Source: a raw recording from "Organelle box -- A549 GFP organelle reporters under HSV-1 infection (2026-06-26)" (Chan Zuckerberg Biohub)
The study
Live A549 human lung adenocarcinoma cells, each well carrying one GFP-tagged organelle marker, are left uninfected or given mCherry-tagged herpes simplex virus 1 (HSV-1) at MOI 3 and imaged on a spinning-disk confocal every 3 h.

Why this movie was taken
It is one field of many in a collection pairing organelle reporters with label-free phase, a DNA stain and a virus signal; nobody chose it for what it shows. This is infected well C2. Top left: GFP-tagged H2BC21, a chromatin marker (maximum projection, which may not span the whole cell depth). Top right: phase reconstructed from brightfield, one plane. Bottom left: the virus's mCherry, which fills infected cells, one plane. Bottom right: Hoechst (DNA), one plane. 7 frames at 0, 3, 6, 9, 12, 15 and 18 h after virus was added; 0.352 µm per pixel. Cells can move, divide or detach unseen between frames. Fluorescence is shown with gamma 0.7 and fixed contrast; the brightest parts can saturate. Bleaching, drift and focus are uncorrected. Uninfected fields (well A2) share the layout.

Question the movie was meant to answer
Do chromatin, DNA stain, cell shape and virus signal change over 18 h after HSV-1 is added, and if so when and in which cells?

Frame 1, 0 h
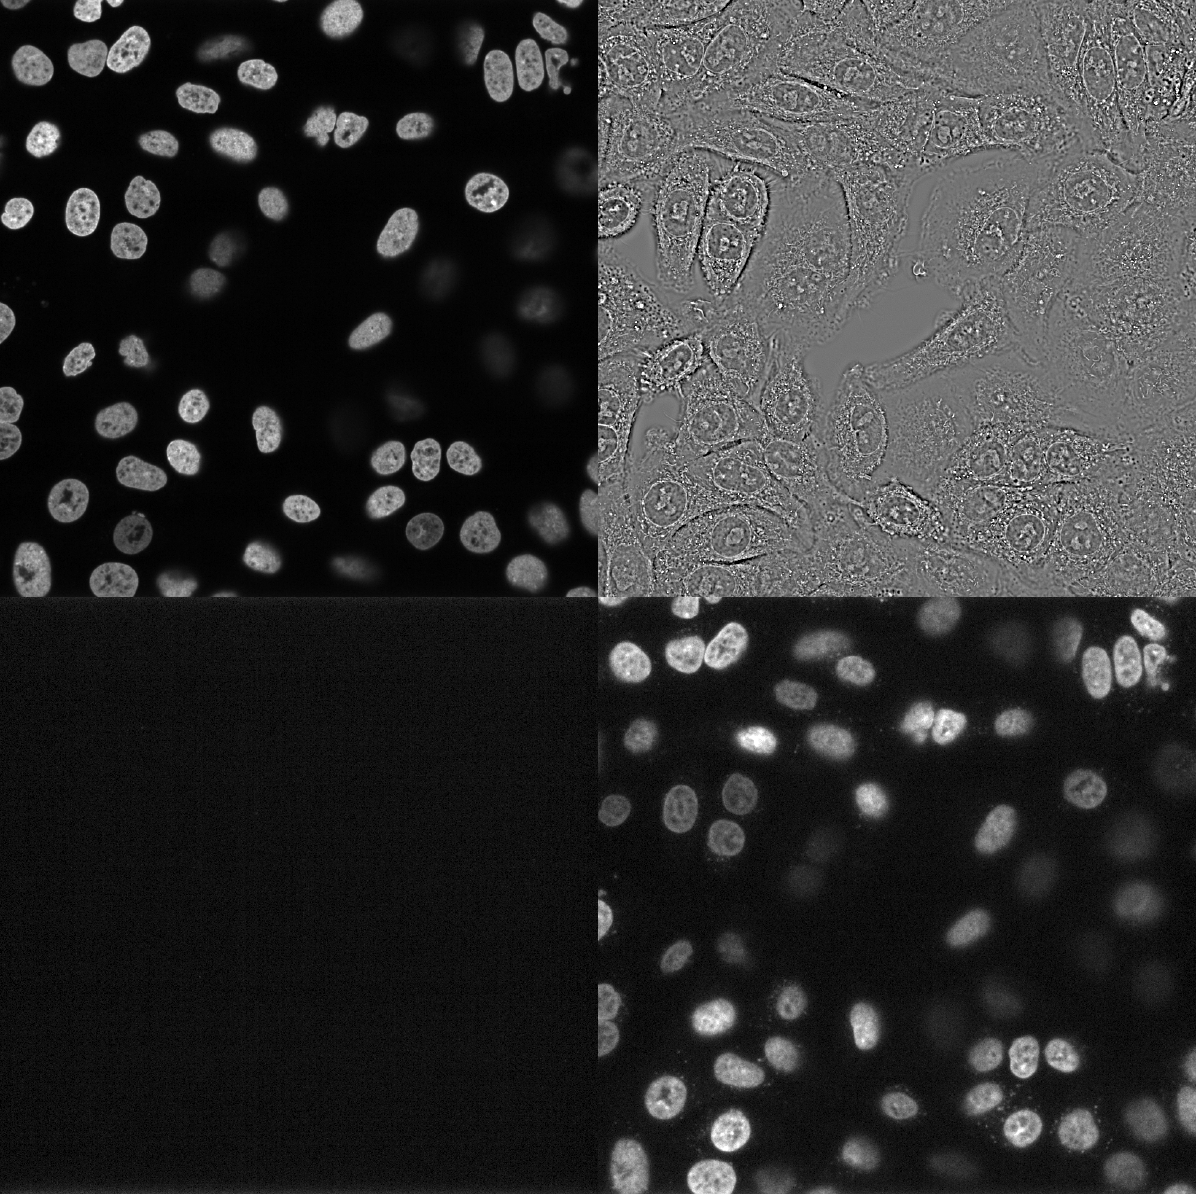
These A549 cells are spread lung epithelial cells whose H2BC21-GFP sits in nucleosomes and reports how chromatin is arranged, while Hoechst reports DNA itself. HSV-1 delivers its genome through nuclear pores, and in other work its transcription, DNA replication and capsid assembly take place in the nucleus, where growing replication compartments push host chromatin toward the nuclear edge. The experiment asks whether and when that happens here, in which cells, and how it relates to mCherry made from the viral genome and to changes in cell shape.

At 0 h the cells look like an ordinary interphase culture. Their chromatin fills oval nuclei in a fine mottled pattern, broken by dark gaps that match nucleoli seen in phase, and Hoechst largely agrees. The cells lie flat in a nearly continuous sheet with a few open gaps. No cell shows mCherry above background, as expected before viral genes are expressed; this cannot tell which cells have taken up virus.

The cells already differ: H2B and Hoechst brightness vary independently, and a few nuclei are lobed or accompanied by small DNA bodies, so such irregularities predate any viral effect. Several nuclei, many in the sheet's right half, are blurred, probably out of focus, so their dimness says little about chromatin.

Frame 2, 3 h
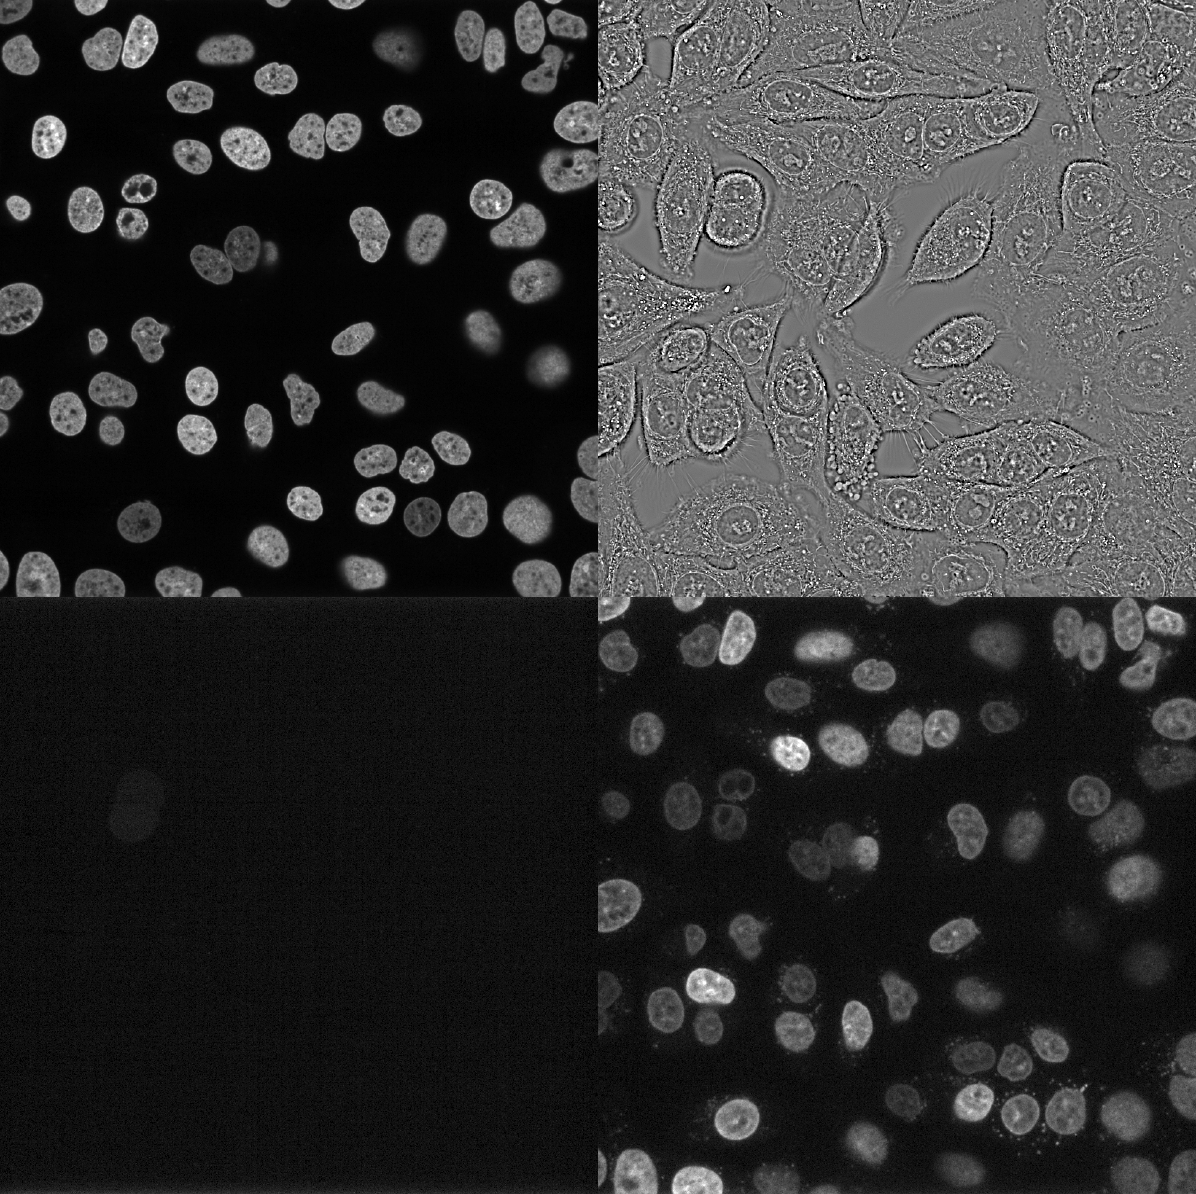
One cell, or a tightly joined pair, has begun making viral mCherry, the first in the field to rise above background. Its faint two-lobed signal matches a rounded, compact body in phase that was flatter and elongated at 0 h. Its two nuclei have shrunk by about a quarter in area, and H2B and Hoechst now line large dark cavities where chromatin was finely mottled before. That fits HSV-1 replication compartments pushing host chromatin outward, but enlarged nucleoli could also leave such cavities, and neither label identifies viral DNA.

Nearly all other nuclei keep mottled chromatin and show no mCherry, so infection is advancing unevenly; these cells may still be infected, with too little reporter to see. Several mCherry-negative cells have pulled in, leaving thin retraction fibres. In the two uninfected fields compared, cells stay spread and bare gaps narrow over the same 3 h, so handling shared by all wells is a weak explanation and early infection a likelier one, though the act of adding virus could contribute. Many blurred nuclei on the right are now sharp and look ordinary, supporting the focus explanation.

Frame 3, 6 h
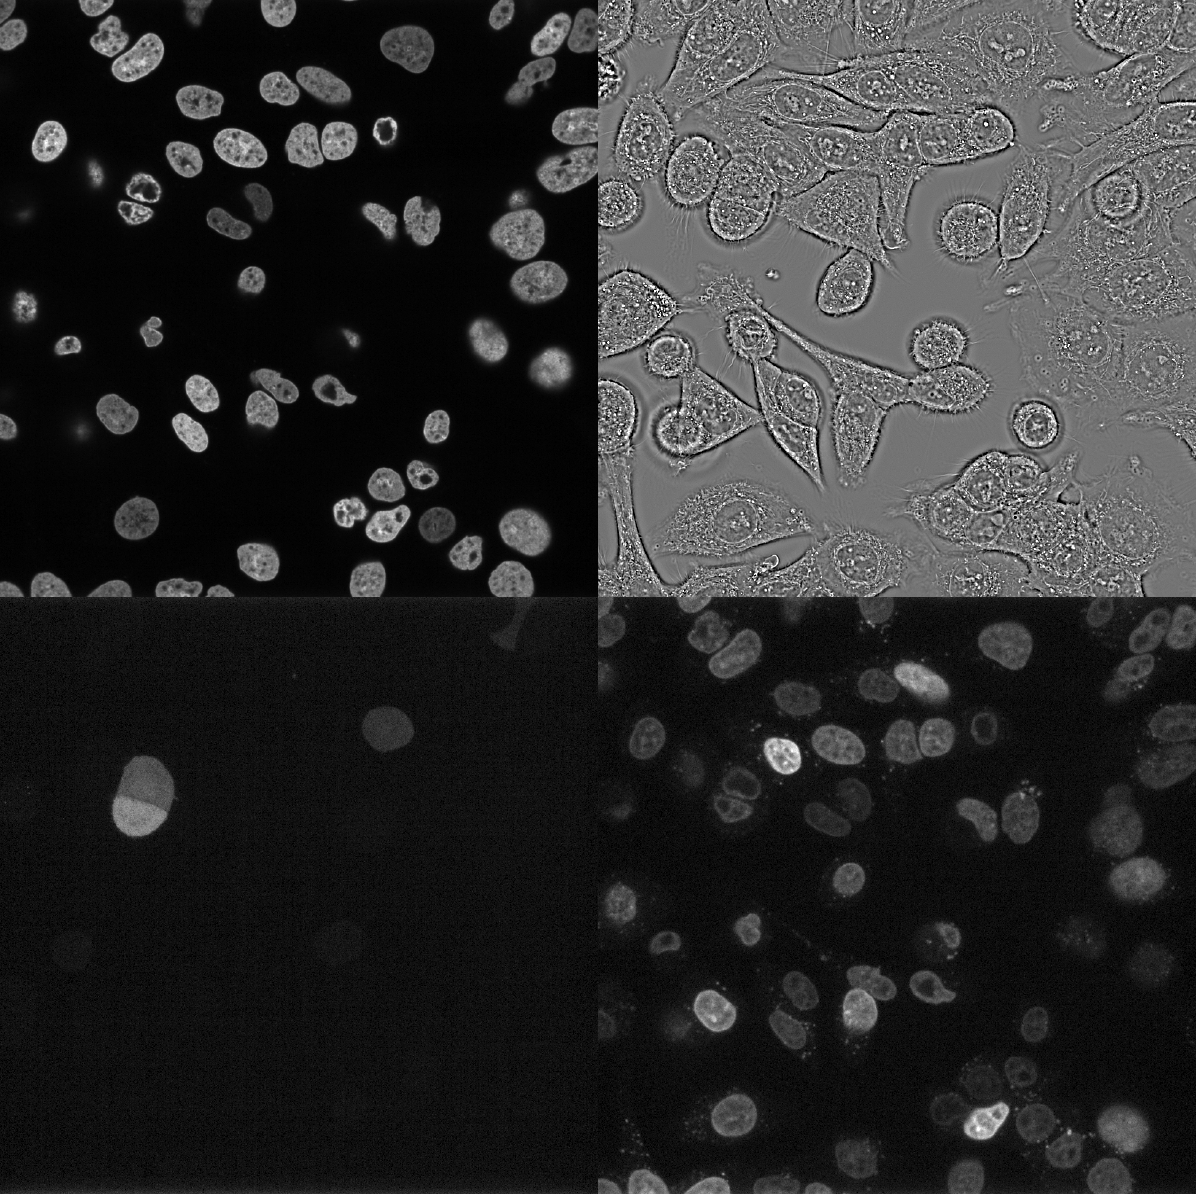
Infection is now advancing in more cells, still out of step. The first mCherry-positive body has brightened strongly, and a sharp straight border separates a brighter half from a dimmer one. It is therefore most likely two tightly joined cells making reporter at different rates. Their H2B is now an irregular rim and strands around larger cavities.

A second clear mCherry-positive cell, at the rounded end of a cell group, had a mottled nucleus at 3 h. That nucleus has shrunk to an H2B and Hoechst ring around a dark centre, probably host chromatin displaced by replication compartments. Two other rounded cells and one spread cell at the top edge are faintly positive, and a few more are barely above background.

Those barely positive cells include two in the lower cluster whose nuclei have acquired large cavities. One nucleus in the chain above them is cavitated with no detectable mCherry, so chromatin rearrangement may precede visible reporter in some cells, by an interval set partly by detection. Rounding and retraction have spread: bare area has risen from about 3% to 11% of the field, including around mCherry-negative cells, whereas the uninfected fields compared keep closing their gaps. That makes infection the likelier cause. Many cells on the right remain flat with mottled chromatin.

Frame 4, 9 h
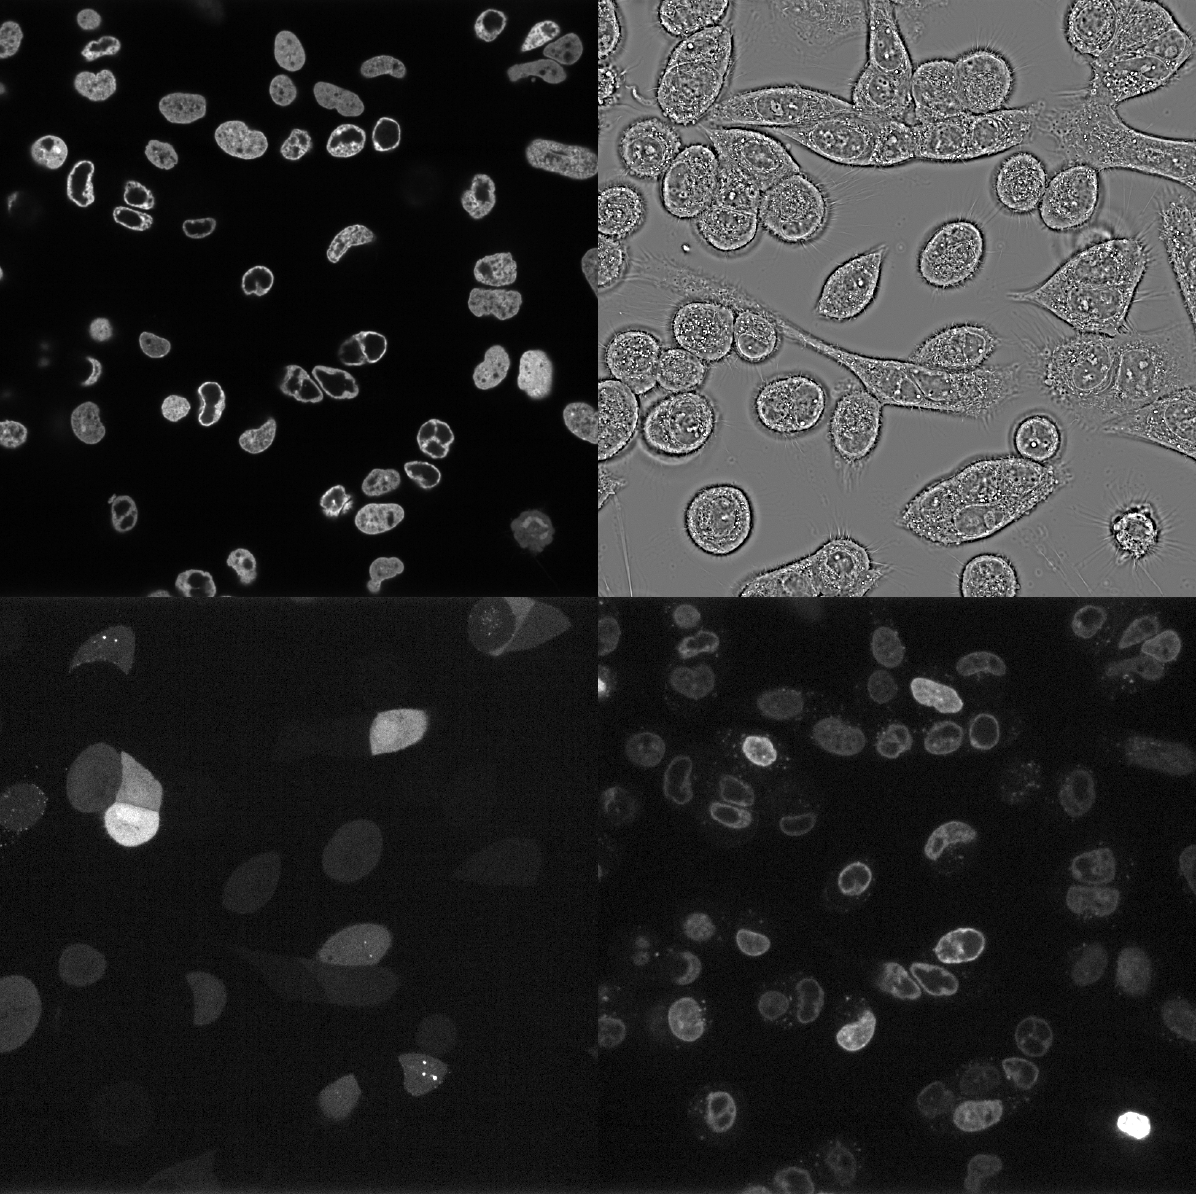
Infection has spread through much of the field since 6 h. About twenty cells now clearly show viral mCherry, at very different levels, and several more are barely above background. Most of the clear positives have H2B and Hoechst pushed into a thin nuclear rim, some with strands crossing the cavity. Cavities this large are hard to explain by nucleoli, which strengthens the case that replication compartments are displacing host chromatin. Hoechst stays weak inside them, so it does not reveal viral DNA there.

The first pair brightened further, and an adjoining third cell has become positive with a rimmed nucleus. The order still varies: a small rimmed nucleus on the pair's other side belongs to a cell with barely detectable mCherry, while one rounded, clearly positive cell keeps mostly coarse mottled chromatin with only a small cavity.

Most cells left of centre have rounded and detached from neighbours, and bare area has more than doubled to about a quarter of the field. On the right, two flat neighbours remain mottled and negative. One mCherry-negative cell at lower right, probably flat at 6 h, has shrivelled around intensely condensed DNA with dim, disorganised H2B. It is probably dying, cause unknown.

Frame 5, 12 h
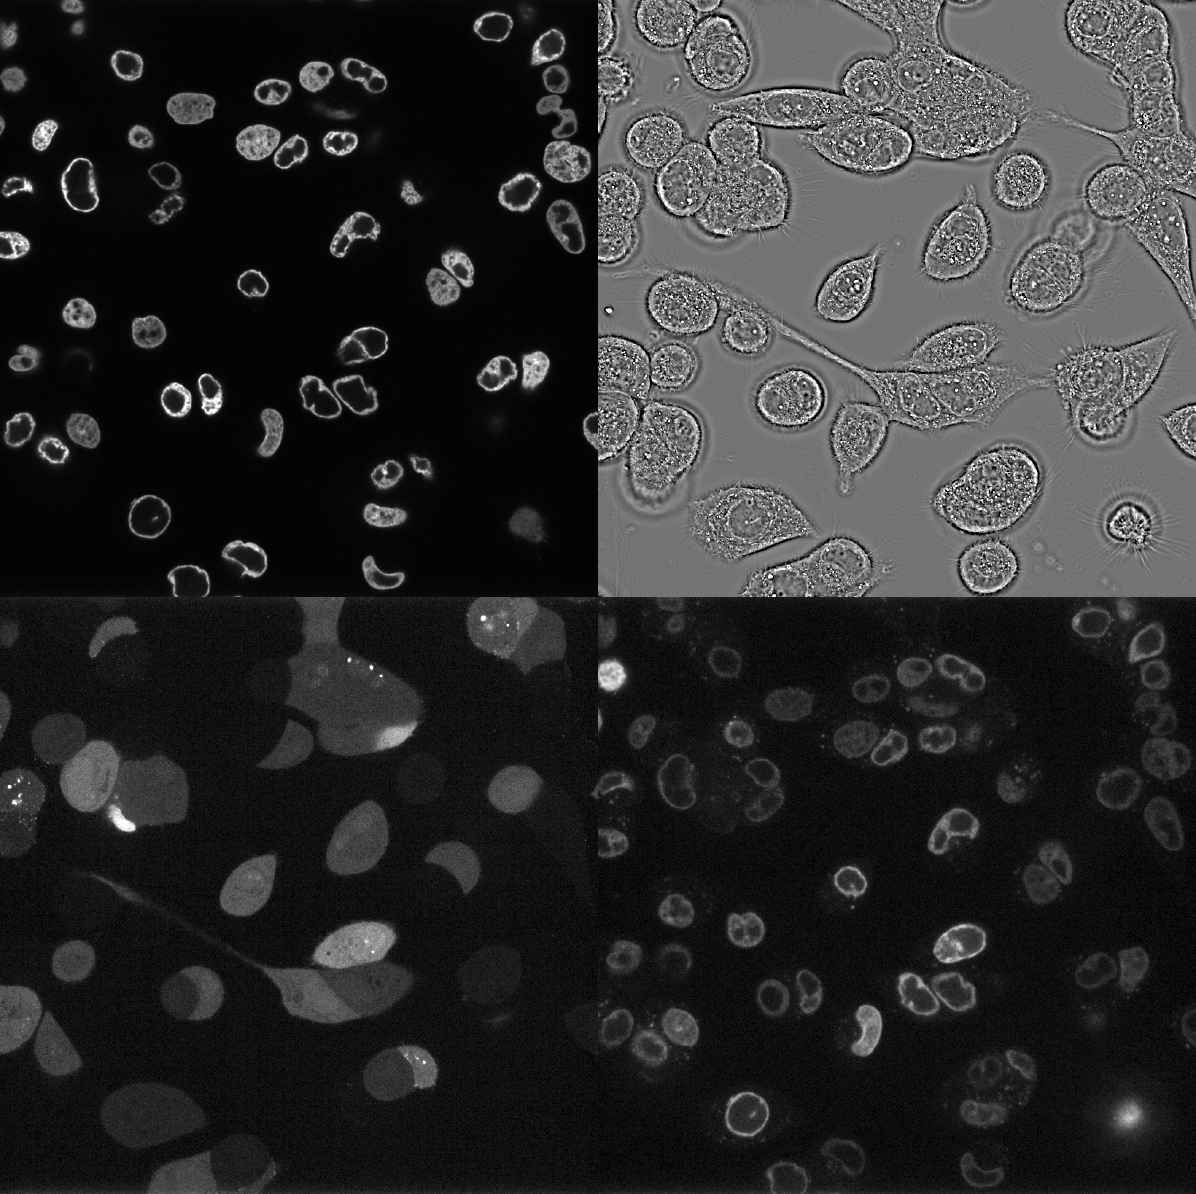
Infection now involves most of the field, and cells already infected are moving further into the late nuclear state. Many more cells show viral mCherry, and most earlier positives have brightened. The central pair has lost most strands crossing its nuclei, leaving thin H2B and Hoechst rims. A positive cell above them, mostly mottled at 9 h, now has a large cavity, so chromatin displacement can largely follow visible reporter too. The elongated cell at the right edge has a cavity with mCherry barely above background.

In the first pair's group, a broad body without internal borders has replaced the dimmer pair member and its almost negative neighbour. Its even mCherry is about a quarter of the pair member's level at 9 h, as expected if the two fused and shared reporter, though displacement out of the imaged plane could contribute; the brighter member survives only as an intense crescent. The upper chain has also become a broad, evenly dim mass with several nuclei and few borders, probably by fusion. The first positive cell there has not shared its reporter: it has contracted to a small patch of undiminished brightness.

The two flat neighbours on the right have contracted, one with a cavity and faint mCherry. Conversely, a rounded cell at lower left has probably respread despite a rimmed nucleus, so rounding may be reversible. A few mottled, mCherry-negative cells remain.

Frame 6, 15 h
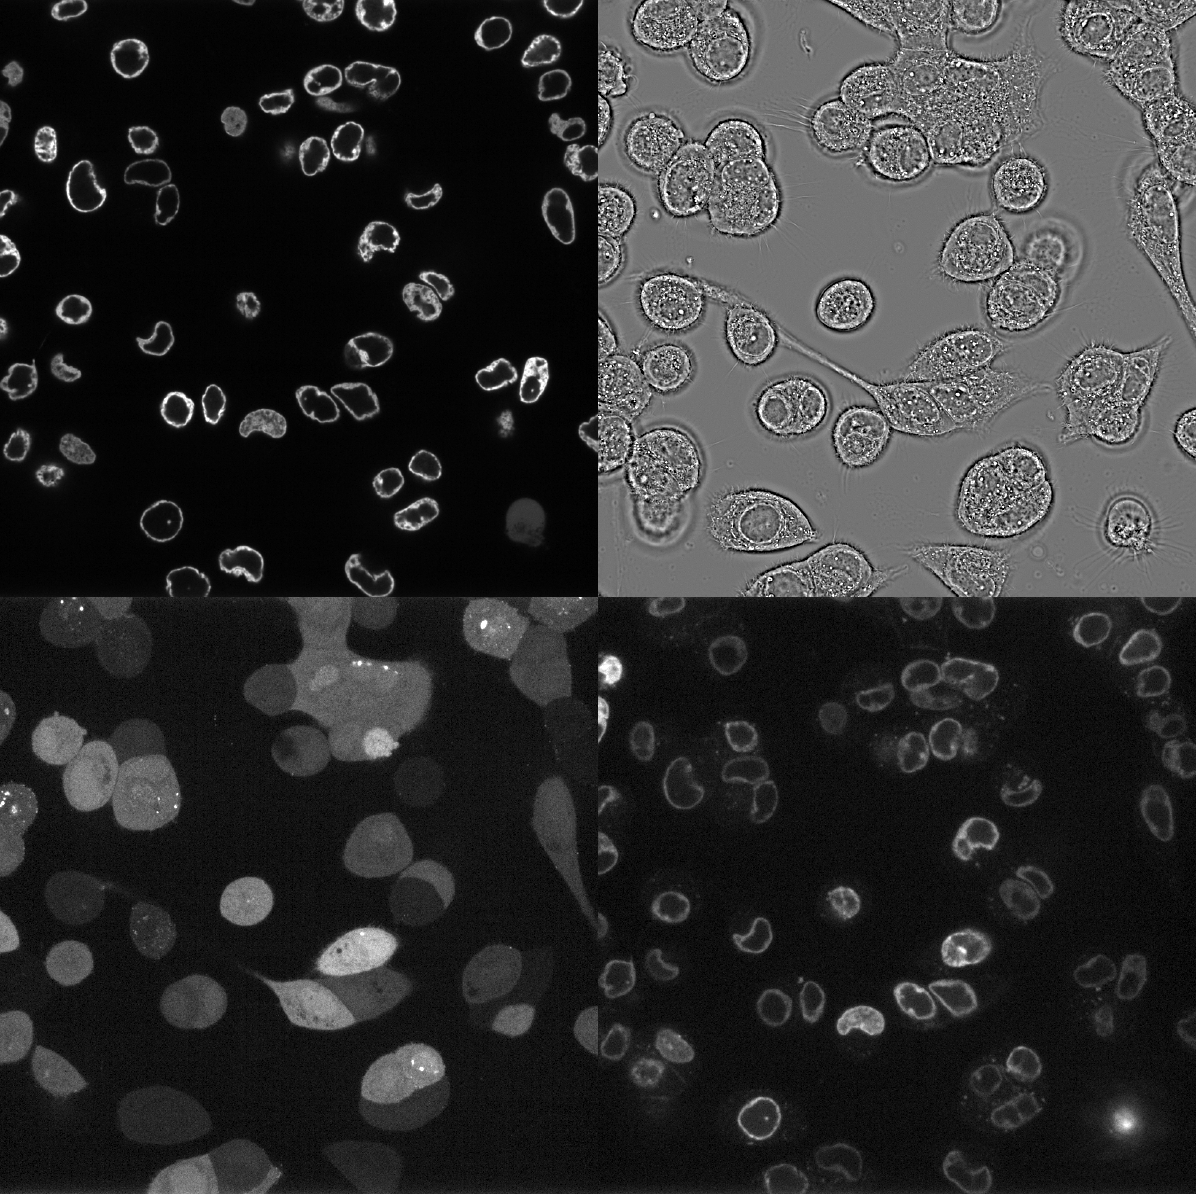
Infected cells keep accumulating reporter, and nuclear takeover is nearly complete. Mottled nuclei beside the upper mass have hollowed to rims, and few uncleared ones remain. The elongated cell at the right edge, already cavitated with barely detectable mCherry at 12 h, has brightened more than tenfold, so there chromatin displacement preceded strong reporter expression.

Evidence for fusion is mixed. In the first pair's group, the intense crescent has gone while the borderless body has brightened about 2.5-fold. Fusion of the last pair member would explain this, but new expression or movement out of the plane could too. In the upper mass, the intense patch is as bright as before and now forms a small, rounded, knobbly cell, so it has stayed separate while the mass around it brightened more than twofold. The round body left of the central pair holds two rimmed nuclei with a boundary still visible between two cells. Its dim half has risen towards the bright half, which has not dimmed, so separate expression fits better than mixing. The central pair also keeps its border.

One positive teardrop cell has rounded up, and its rimmed nucleus now shows coarse clumps; rounding or early nuclear collapse could do this.

